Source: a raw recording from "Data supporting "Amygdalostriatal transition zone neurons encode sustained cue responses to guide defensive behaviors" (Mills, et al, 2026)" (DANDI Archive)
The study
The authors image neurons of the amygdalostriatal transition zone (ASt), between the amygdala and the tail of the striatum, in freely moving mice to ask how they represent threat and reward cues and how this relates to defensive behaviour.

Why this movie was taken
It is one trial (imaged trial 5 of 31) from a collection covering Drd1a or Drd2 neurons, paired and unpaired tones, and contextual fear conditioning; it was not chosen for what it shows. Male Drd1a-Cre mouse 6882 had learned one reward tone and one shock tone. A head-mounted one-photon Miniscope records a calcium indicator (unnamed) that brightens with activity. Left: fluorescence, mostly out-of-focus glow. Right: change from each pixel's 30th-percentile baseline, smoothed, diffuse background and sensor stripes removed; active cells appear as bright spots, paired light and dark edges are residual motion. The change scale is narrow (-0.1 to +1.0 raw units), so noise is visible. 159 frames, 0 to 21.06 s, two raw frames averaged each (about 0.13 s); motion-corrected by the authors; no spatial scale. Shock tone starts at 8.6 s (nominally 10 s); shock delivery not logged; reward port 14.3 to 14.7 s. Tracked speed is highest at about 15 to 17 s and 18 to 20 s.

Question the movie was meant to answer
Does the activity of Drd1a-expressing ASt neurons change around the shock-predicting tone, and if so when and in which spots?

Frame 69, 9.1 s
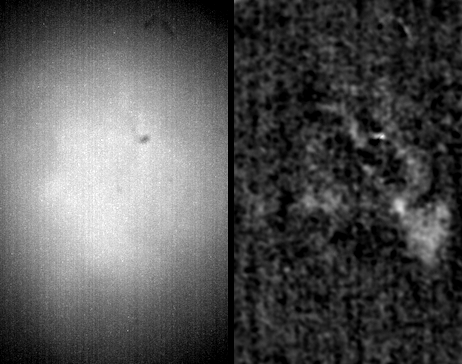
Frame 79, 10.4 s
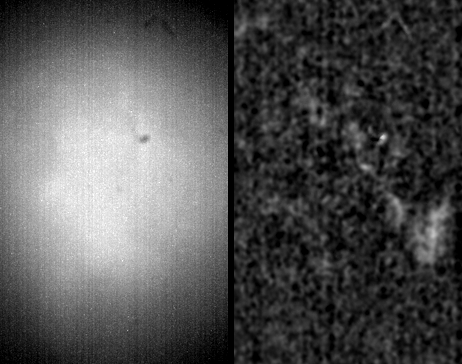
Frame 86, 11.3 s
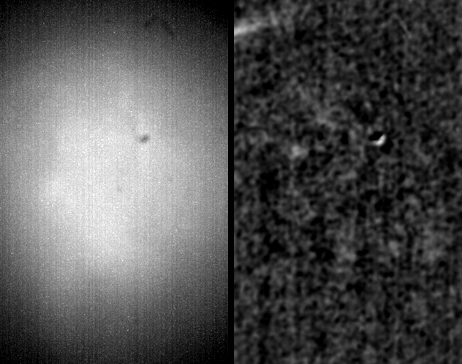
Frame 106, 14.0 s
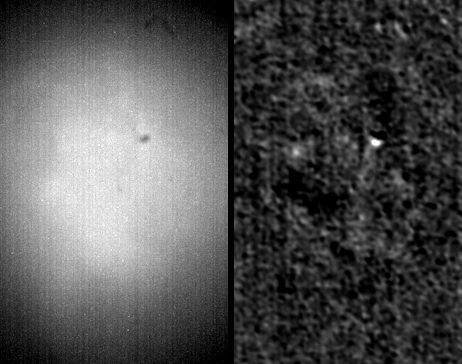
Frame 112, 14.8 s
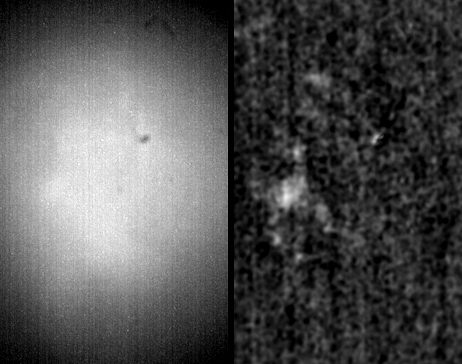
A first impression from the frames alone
The same layout of Drd1a signal appears after shock-tone onset and again about 9.8 s later, strongest both times in one far-side territory. Seen: from 8.9 s, far-side tissue brightens most (about 4%), with a weak arc near the speck and a central patch. From 18.4 to 18.8 s the far side (about 6%), arc and central patch return in closely matching places while the whole field gains about 4%. The decays are smooth, and speck shifts are a fraction of a pixel. Known: tail-of-striatum D1 neurons in threat-conditioned mice respond to tone onset and to foot shock [PMC12139847]. Inference: one ASt territory may receive both cue and probable shock input, as expected if learning lets the tone recruit shock-responsive cells. Shock was not logged, cells are not resolved, and a fixed pattern of labelling, focus or blood absorption could also give a repeated layout.

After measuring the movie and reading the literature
One brain patch lights for warning and shock
In one trial of one trained mouse, the same patch in a brain area beside the amygdala brightened when the warning tone began and again, by a similar local amount, when the shock was due, but hardly at all when the mouse started moving in between; two other trained mice did not show such a shared patch.

The evidence is one trial of one mouse, and the key feature is absent in 2 of 2 other paired mice.

Drd1a neurons of the amygdalostriatal transition zone were imaged while a trained mouse heard a shock-predicting tone. The first reader noticed that one far-side patch lit up just after tone onset and again near tone end. That is correct. The patch peaks at 3.9% and later at 7.3%, against field-wide peaks of about 1.3% and 4.6%.

The layout repeats beyond chance: band-passed maps correlate at 0.68, against at most 0.25 for shifted maps, and motion, zoom, focus and brightness terms do not account for it. Most of this is the one patch. Elsewhere the correlation is 0.34, the arc and centre are weak, and an upper arc belongs only to the late event. Even the patch differs at its edges: 831 pixels are shared, but 337 tone-only and 148 late-only pixels hardly respond the other time.

The useful new measurement is specificity. Relative to its immediate surround and with cross-validated masks, the patch gains 1.18% (tone) and 1.11% (late), although the field-wide gain is twice as large late. In the third abrupt field-wide rise, at 15.2 s as the mouse began to move faster, it gains 0.05-0.20%. So it joins 2 of 3 such rises. A fixed map of labelling or blood absorption scaled by brightness predicts 3 of 3. Coarser measures do not separate the third event.

The late event is probably the shock: Methods describe a 0.1 s shock co-terminating with the 10 s tone, the rise begins at 18.53 s, and speed surges. Delivery is not logged.

Both other paired mice brighten field-wide near tone end; two unpaired mice and one reward-tone mouse do not. At tone onset only one of the two does so cleanly; the other rises 0.83 s after the log, as the mouse enters the reward port. Neither shares a territory between events: map correlations are near zero. No second trial of this mouse was available.

Biologically, this is modest. The source paper reports shock-responsive Drd1a subsets, a small transient shock-tone preference in a mainly Drd1a cluster, and per-cell co-responsiveness, but a Drd1a population mean not different from unpaired mice; I found nothing on where in the field such cells lie. A study of D1R+ neurons in the neighbouring ventral tail striatum, possibly including this zone, found about half of tone responders also responding to footshock, both in one hotspot, with tone responses growing with learning (PMC9897731). The patch is best read as a possible single-trial example of that convergence. Seen: one patch, two moments. Untested: shared cells, learning, and recurrence.

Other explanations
1. Fixed labelling, absorption or illumination pattern scaled by any global rise: predicts a constant patch-to-field ratio. Local/whole ratio is 0.83, 0.37, 0.09-0.14 and 0.08 for tone, late, 15-16 s and clip-start events. Disfavoured as sole cause (about 7%); tissue borders may still shape the outline.
2. Motion or defocus: shift change at most 0.3 px; regressors explain 1-2% of whole-map variance (15-20% inside the patch region) and the map match is unchanged when they are removed. Thin lines near the speck may be partly motion. About 5% for the patch.
3. Movement or startle at both times: the 15-16 s event has speeds of 207-262 px/s with almost no patch, and speed is only 12-38 px/s at about 9-12 s (record), so ordinary locomotion is disfavoured. A startle or orienting response below tracking resolution is not excluded (about 13%).
4. One out-of-focus neuron, or two neighbouring sources blurred together. The event-specific edges favour partly different sources. Not separable; this concerns identity, not the event.
5. Late event is tone offset or something else, not shock: unlogged (about 10%). In 6933 the late rise starts about 0.3-0.4 s after logged tone end, so log timing is uncertain by about that much.
6. Haemodynamics or autofluorescence: rise within 0.3-0.4 s and decay over 1-2 s fit GCaMP better; no reference channel (about 4%).

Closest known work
PMC9897731 (opened, passages read): closest. Single-cell Ca imaging of D1R+ neurons in the ventral tail striatum next to the amygdala, which the authors say might include the amygdala-striatum transition zone. 45 of 163 respond to footshock; tone responders increase with fear learning; about half of tone responders also respond to footshock; both types lie in a posterior-ventral hotspot. Left as new here: only that, in one trial, one contiguous patch within a single ASt field is active at both moments with similar local amplitude.
PMC12139847 (opened, passages read): tail-of-striatum D1 fibre photometry; tone-onset transient in threat-conditioned mice plus shock responses, supporting the first reader's citation. No spatial information.
PMC13592531 (opened, passages read): source, see above.
PMC9839702 (opened, passages read): CeA Calcrl+ neurons, threat representation ordered along a rostro-caudal axis; different area and cell type.
PMC10636191 (abstract only): auditory striatum tone responses potentiate in fear conditioning.
PMC3020219 (abstract only): stable spatial pattern of lateral amygdala neurons activated by fear conditioning.

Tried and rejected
Fixed multiplicative map, motion/zoom/defocus, duplicate frames, saturation, quantisation and display processing were tested and disfavoured as main causes. Could averaging, projection or excerpting make it? Two raw frames are averaged, which blurs onsets by about 0.13 s but cannot create a patch; the change panel's baseline and background subtraction were avoided by measuring on the left panel; no depth projection beyond one-photon blur, which can merge separate sources into one patch. The excerpt is one trial, so chance repetition across trials is untested.
Set aside: raw map correlation (0.80), since the late event correlates 0.83 with the 15-16 s event; a wide-ring patch excess, which also gives +1.0% in that event. By those two coarser measures the patch is not specific.
Withdrawn after checking: that both other paired mice jump cleanly at tone onset (6933 does not). Onset jumps are not unique in any mouse: 0.8-3.1% of other times match or exceed them, and 6933 has a jump of 6.5 elsewhere against 1.58 at onset. A shared territory was sought in other mice and not found; obvious late spots there show the measure works.

